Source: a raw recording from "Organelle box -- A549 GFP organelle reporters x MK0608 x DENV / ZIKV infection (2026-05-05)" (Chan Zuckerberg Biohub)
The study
Live A549 human lung adenocarcinoma cells carry one GFP organelle marker and one mCherry virus reporter. Wells combine the antiviral MK-0608, which blocks viral genome replication, or its solvent DMSO with no infection or infection by dengue (DENV) or Zika (ZIKV) virus, matched to the reporter.

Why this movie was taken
It is one of 16 fields of well D2, uninfected with DMSO (vehicle), a control for the infected and drug-treated wells; fields may overlap. Top left: GFP-G3BP1, a stress granule marker. Top right: label-free phase, one plane. Bottom left: mCherry pAL40, the DENV infection sensor. Bottom right: merge, GFP green, mCherry magenta. From general knowledge, not the record, such sensors are anchored in the endoplasmic reticulum and move to the nucleus when cut by the viral protease. Spinning-disk confocal, 0.353 µm per pixel; four frames, at 0, 6, 12 and 18 h after the first, so cells can move, divide or detach unseen. GFP is a maximum projection that may not span the cells' depth. Contrast is fixed, with gamma 0.7; the brightest parts can saturate. Bleaching, drift and focus are uncorrected.

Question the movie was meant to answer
Without virus or antiviral, how are G3BP1 and the sensor distributed, and do they or the cells change over 18 h?

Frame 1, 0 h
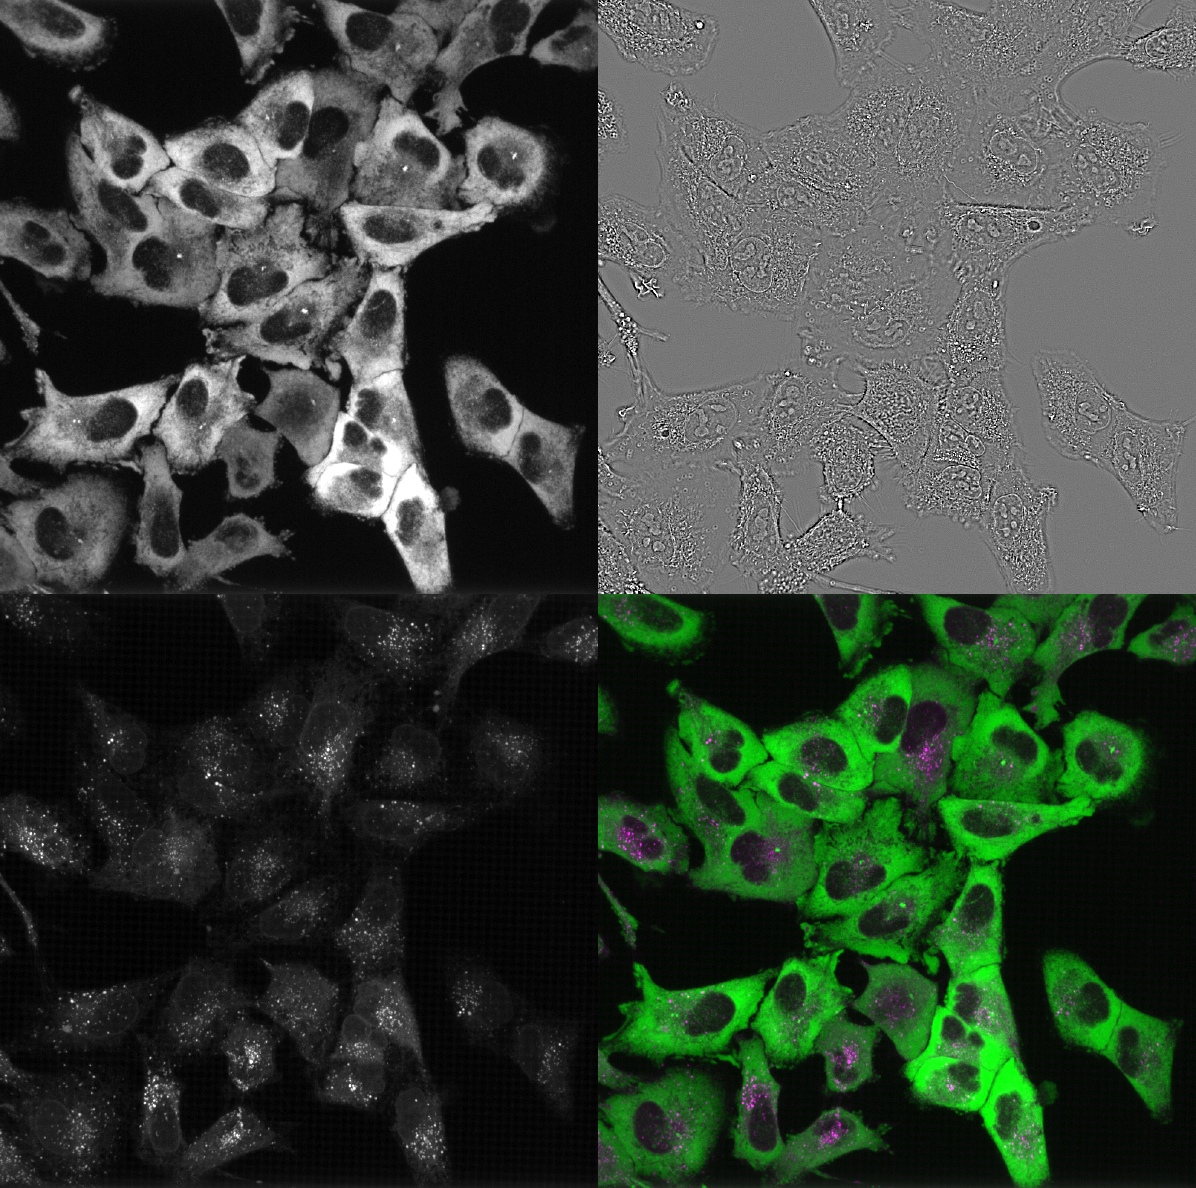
These A549 lung carcinoma cells are unstressed by the usual G3BP1 criterion: the protein is spread through the cytoplasm and strongly excluded from interphase nuclei, with no field of granules in any cell. G3BP1 is an RNA-binding protein that, in other work, condenses with mRNAs released from polysomes into stress granules when translation stops (PMC10824102). Many cells do hold one or two small, bright G3BP1 spots, often beside the nucleus; so few per cell suggests a centrosome-associated pool or a minor condensate rather than a stress response, but no marker here settles it. G3BP1 level differs severalfold between neighbours, probably from uneven transgene expression.

The DENV sensor should stay tethered to the ER until viral protease frees it to enter the nucleus. Here faint reticular haze and nuclear rims fit ER. Nuclei are not empty of sensor: their haze roughly matches the nearby cytoplasm, perhaps from ER above and below the nucleus or a little free reporter. That is the baseline without virus. The brightest signal is clustered perinuclear puncta, perhaps lysosomes, where mCherry can stay fluorescent (PMC3931630).

The culture is already proliferating: two ragged-edged cells are joined by a short, thick stalk, probably the intercellular bridge of a recent division. The cells form loose islands with ruffled free edges and room to migrate and divide. With only vehicle present, the next 18 h test whether culture and imaging provoke granules, sensor relocation or cell loss.

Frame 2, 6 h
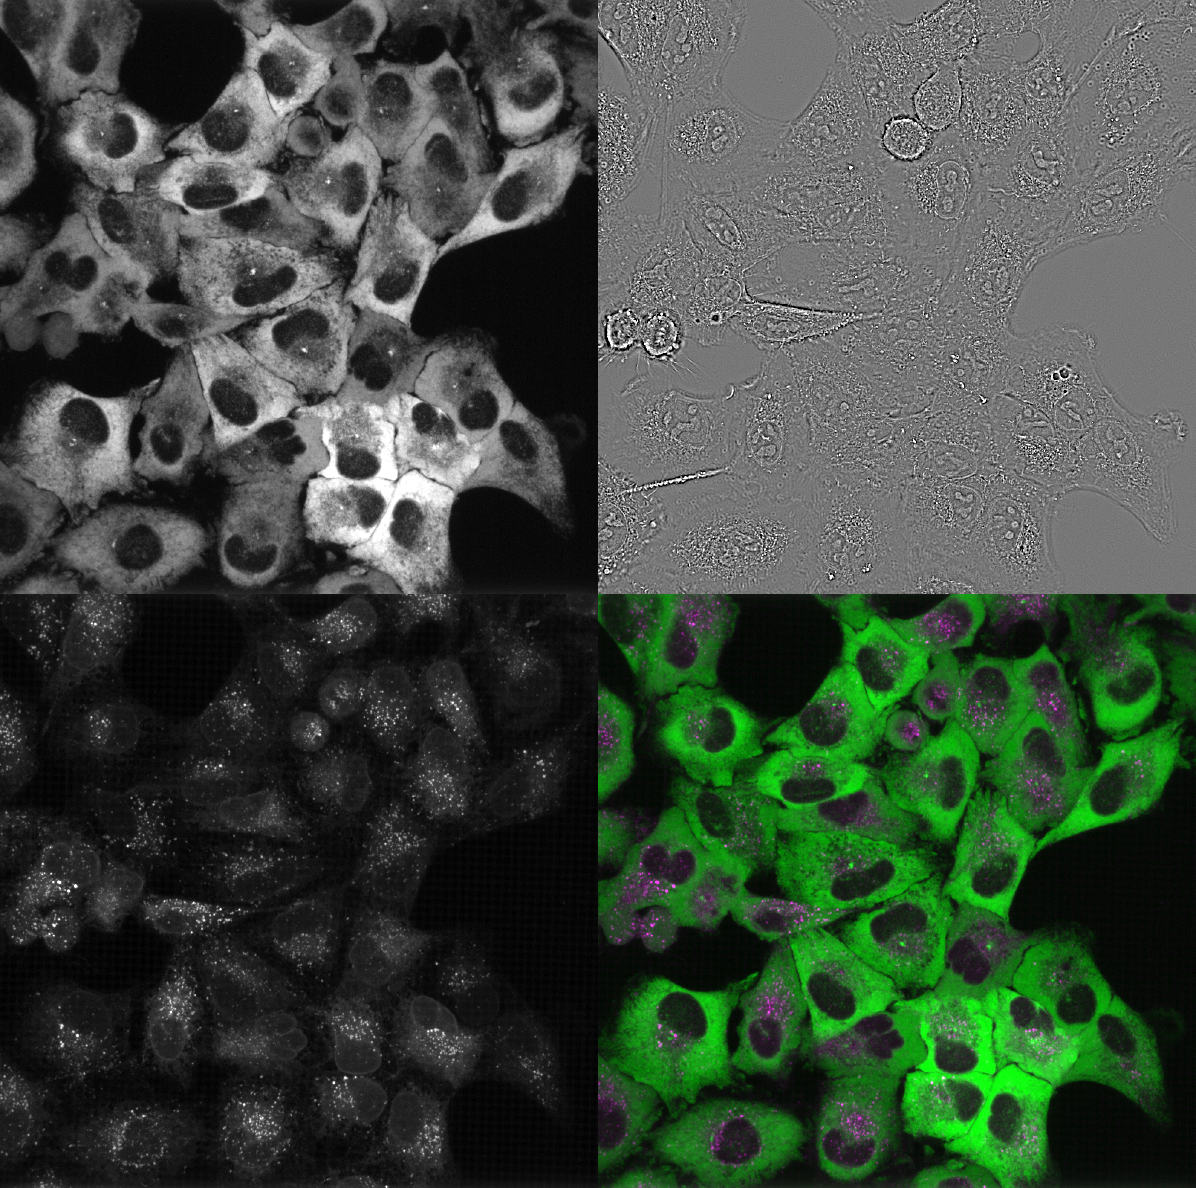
The A549 cells have spread and closed much of the open space between islands. More cells now occupy the field, but division, migration into view and drift cannot be apportioned across a 6 h gap. Division probably contributes, because two rounded pairs appear to be at different stages of it. In the pair at a free edge, still held to the substrate by fine retraction fibres, G3BP1 fills both cells almost evenly with no dark nucleus. This fits late mitosis, when the nuclear envelope has broken down and cytoplasmic protein mixes with the chromosomes. In the other pair, deeper in the sheet, each cell already has a small central zone that excludes G3BP1, and one has a weaker phase edge. These fit daughters that have rebuilt nuclei and begun to reattach, although no chromosome marker excludes rounding for another reason.

In the flat interphase cells G3BP1 remains diffuse in the cytoplasm, with no field of granules, so growth and imaging have not provoked an evident stress response. Many cells again carry one or two compact spots near the nucleus, which modestly favours a centrosome-associated pool. The strongly expressing cluster persists, its cells now broader and closely apposed.

Sensor remains in perinuclear puncta, reticular haze and rims. Nuclear haze still about equals that of nearby cytoplasm, with no rise since the start, so there is no sign of cleavage.

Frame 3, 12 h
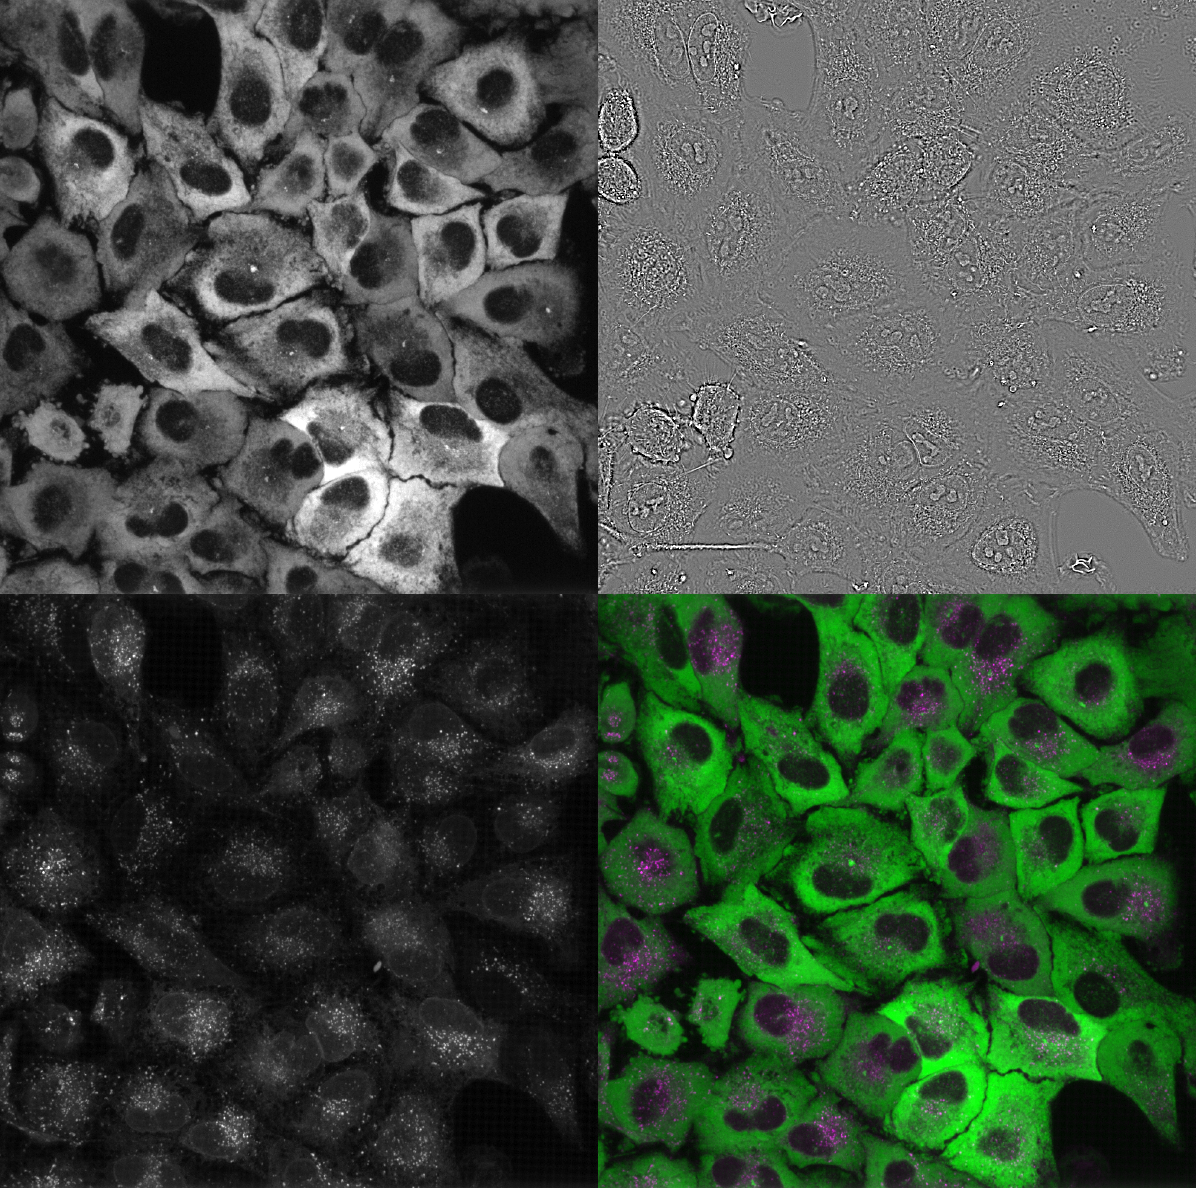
The A549 cells have continued to fill the substrate: the two large gaps are mostly occupied or narrowed, leaving polygonal neighbours separated by thin seams. Spreading, migration and proliferation probably all contribute. Three matched pairs fit ongoing division, and their G3BP1 suggests successive steps of leaving mitosis. In two thick, rounded cells joined at a narrow contact, only a faint central shadow is low in G3BP1. Two ragged-edged cells with G3BP1-filled protrusions hold very small, irregular, incompletely cleared nuclei. In two small angular cells the nuclei already exclude G3BP1 well. The last may be an earlier rounded pair after flattening, but 6 h gaps prevent tracing them. So G3BP1 is probably removed from the nucleus as the envelope reseals and the nucleus expands, although cytoplasm above and below the nucleus could also mask exclusion in thick cells.

In flat cells, even crowded ones, G3BP1 remains diffuse and excluded from nuclei. The large central cell, recognisable at earlier times, still has one bright juxtanuclear spot. That favours a persistent structure, such as a centrosome-associated pool, over a transient stress response, without identifying it.

Sensor remains in perinuclear puncta, haze and faint nuclear rims. Nuclear haze is still about level with nearby cytoplasm, with no strong nuclear filling that would suggest cleavage. Widespread cell loss is not evident.

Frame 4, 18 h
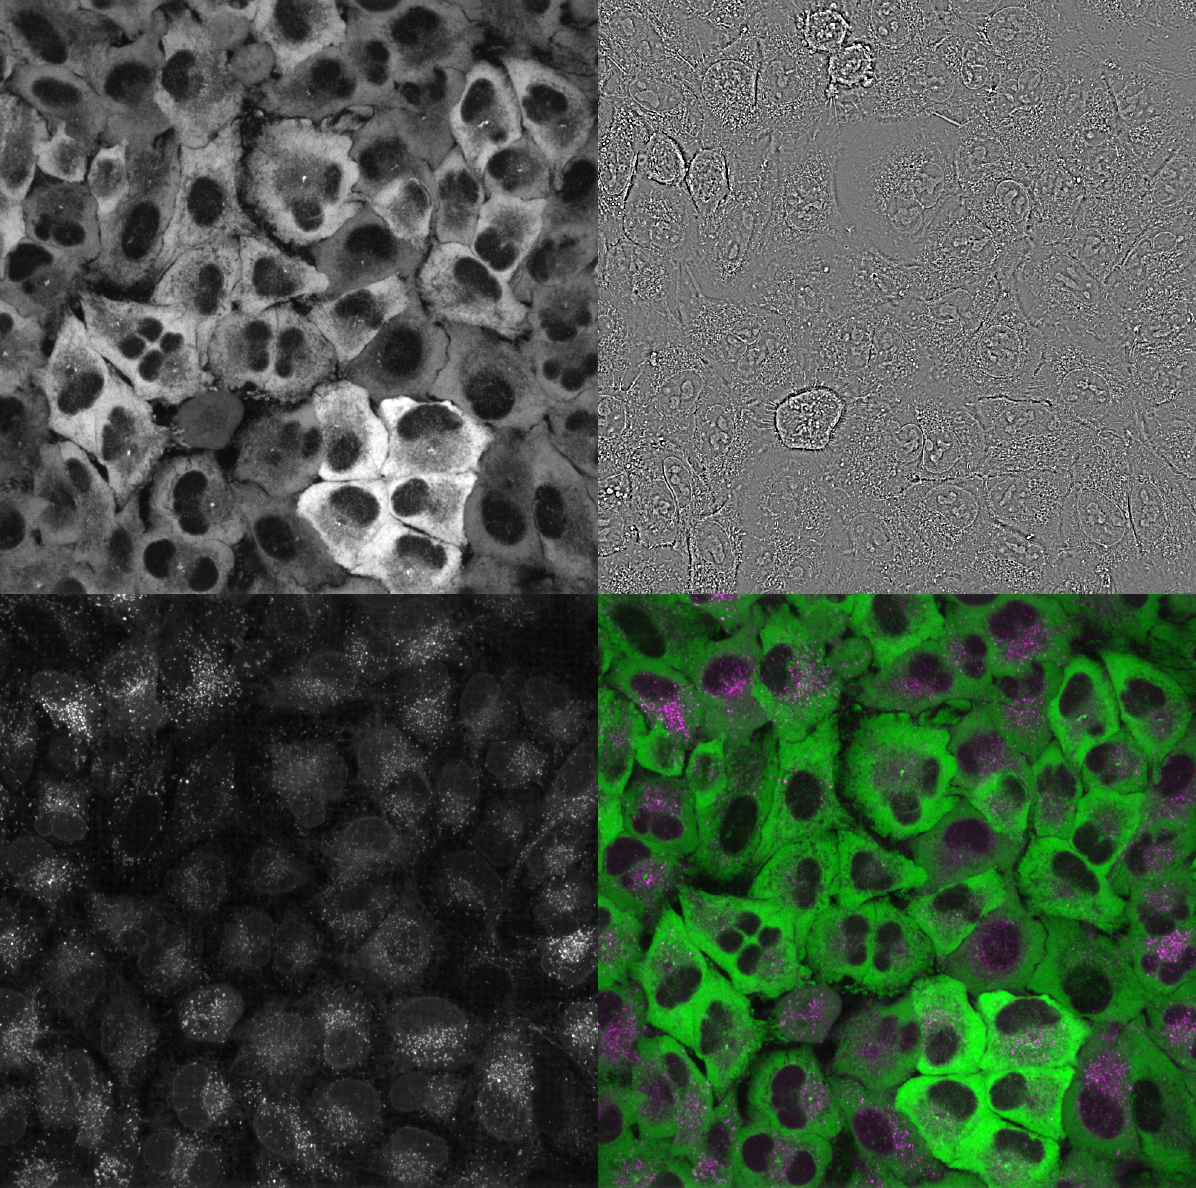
The A549 cells have become nearly confluent, and proliferation is probably a major contributor. The bright G3BP1 cluster now resolves as five closely fitted cells, up from four, and two cells near the centre share a straight seam with mirror-image nuclei, as recent sisters would. Two small, thick cells touching at their edges may be another new pair. A rounded cell near the central sisters, still anchored by fine fibres, shows dim G3BP1 with only a slight central dip and no dark nucleus. This fits mitosis, when nuclear-envelope breakdown lets cytoplasmic protein mix, though chromosomes are unlabelled. Elsewhere four small nuclear bodies sit in what looks like one cytoplasm. G3BP1 spots and sensor puncta cluster on two opposite sides of them, as if two sets of organelles were present, so this may be a binucleate cell with lobed nuclei after failed cytokinesis, or two sisters whose border is unresolved.

G3BP1 remains diffuse with one or two juxtanuclear spots in many cells, so crowding and 18 h of culture have triggered no evident stress-granule response. Sensor puncta and faint rims persist. Nuclear haze varies between cells but on average still about matches nearby cytoplasm, as it did at the start, so it gives no evidence of cleavage. A ragged rounded pair, whose G3BP1 also shows no clear nucleus, could be dividing or dying, but widespread loss is absent.

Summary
These uninfected A549 cells behaved as a growing, spreading epithelial culture. Cells covered roughly 60% of the field at 0 h, three quarters at 6 h, nearly 90% at 12 h and almost all of it at 18 h. Division probably ran throughout: a pair joined by a thick stalk at 0 h, and rounded or small matched pairs at 6, 12 and 18 h. Some rounded cells at 6 and 18 h had lost G3BP1's nuclear exclusion, and thick pairs at 12 h had only partly regained it, as expected around mitosis. Spreading, migration and drift cannot be separated from division across 6 h gaps.

G3BP1, an RNA-binding protein that in other work condenses with mRNAs released from polysomes (PMC10824102), stayed diffuse in the cytoplasm and largely outside interphase nuclei. Many cells carried one or two compact juxtanuclear spots. The DENV sensor, presumably ER-tethered, gave a reticular haze, nuclear rims and a nuclear haze about as bright as nearby cytoplasm from the first frame. Its brighter perinuclear puncta, perhaps lysosomal mCherry, persisted throughout.

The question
The movie answers this partly: clearly for the distributions, less so for cell fate. All four frames show diffuse cytoplasmic G3BP1 without fields of granules, and sensor in puncta, haze and rims. Neither pattern changed evidently over 18 h: diffuse sensor in nuclei stayed at about 1.0 to 1.2 times that in nearby cytoplasm, with similar values in another field of this well and in one uninfected MK-0608 field. A comparable ER-anchored reporter in U2OS cells likewise showed no nuclear increase without virus (PMC9640912). The nuclear haze is therefore a baseline, from ER over the nucleus or a little free reporter, against which infected wells must be judged. The cells did change, becoming crowded with no widespread loss. Brief granules or deaths between frames could be missed. Small intensity changes are uninterpretable because bleaching and focus are uncorrected. One field cannot show what vehicle does, since there is no untreated comparison here.

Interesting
First, the juxtanuclear G3BP1 spot recurs in every frame, including at 0, 6 and 12 h in the large central cell. It could be a centrosome-associated pool or a small condensate. I am confident it recurs, but unsure of its identity. Pericentrin or γ-tubulin staining, and cycloheximide, which inhibits canonical stress granules, would discriminate.

Second, several cells have lobed or multiple nuclear bodies, from 0 h onward. At 18 h four bodies lie in one apparent cytoplasm with G3BP1 spots and sensor puncta on two opposite sides. Failed cytokinesis is possible, as are two sisters with an unresolved border; confidence is moderate, because projection can overlay cells. A DNA dye, membrane label and imaging every few minutes would test this.

Third, strongly G3BP1-expressing cells stay clustered through 18 h, numbering four, then five. Expression level may be inherited within a clone; confidence is low to moderate. Lineage tracking and sorting high and low expressers for regrowth would test it.

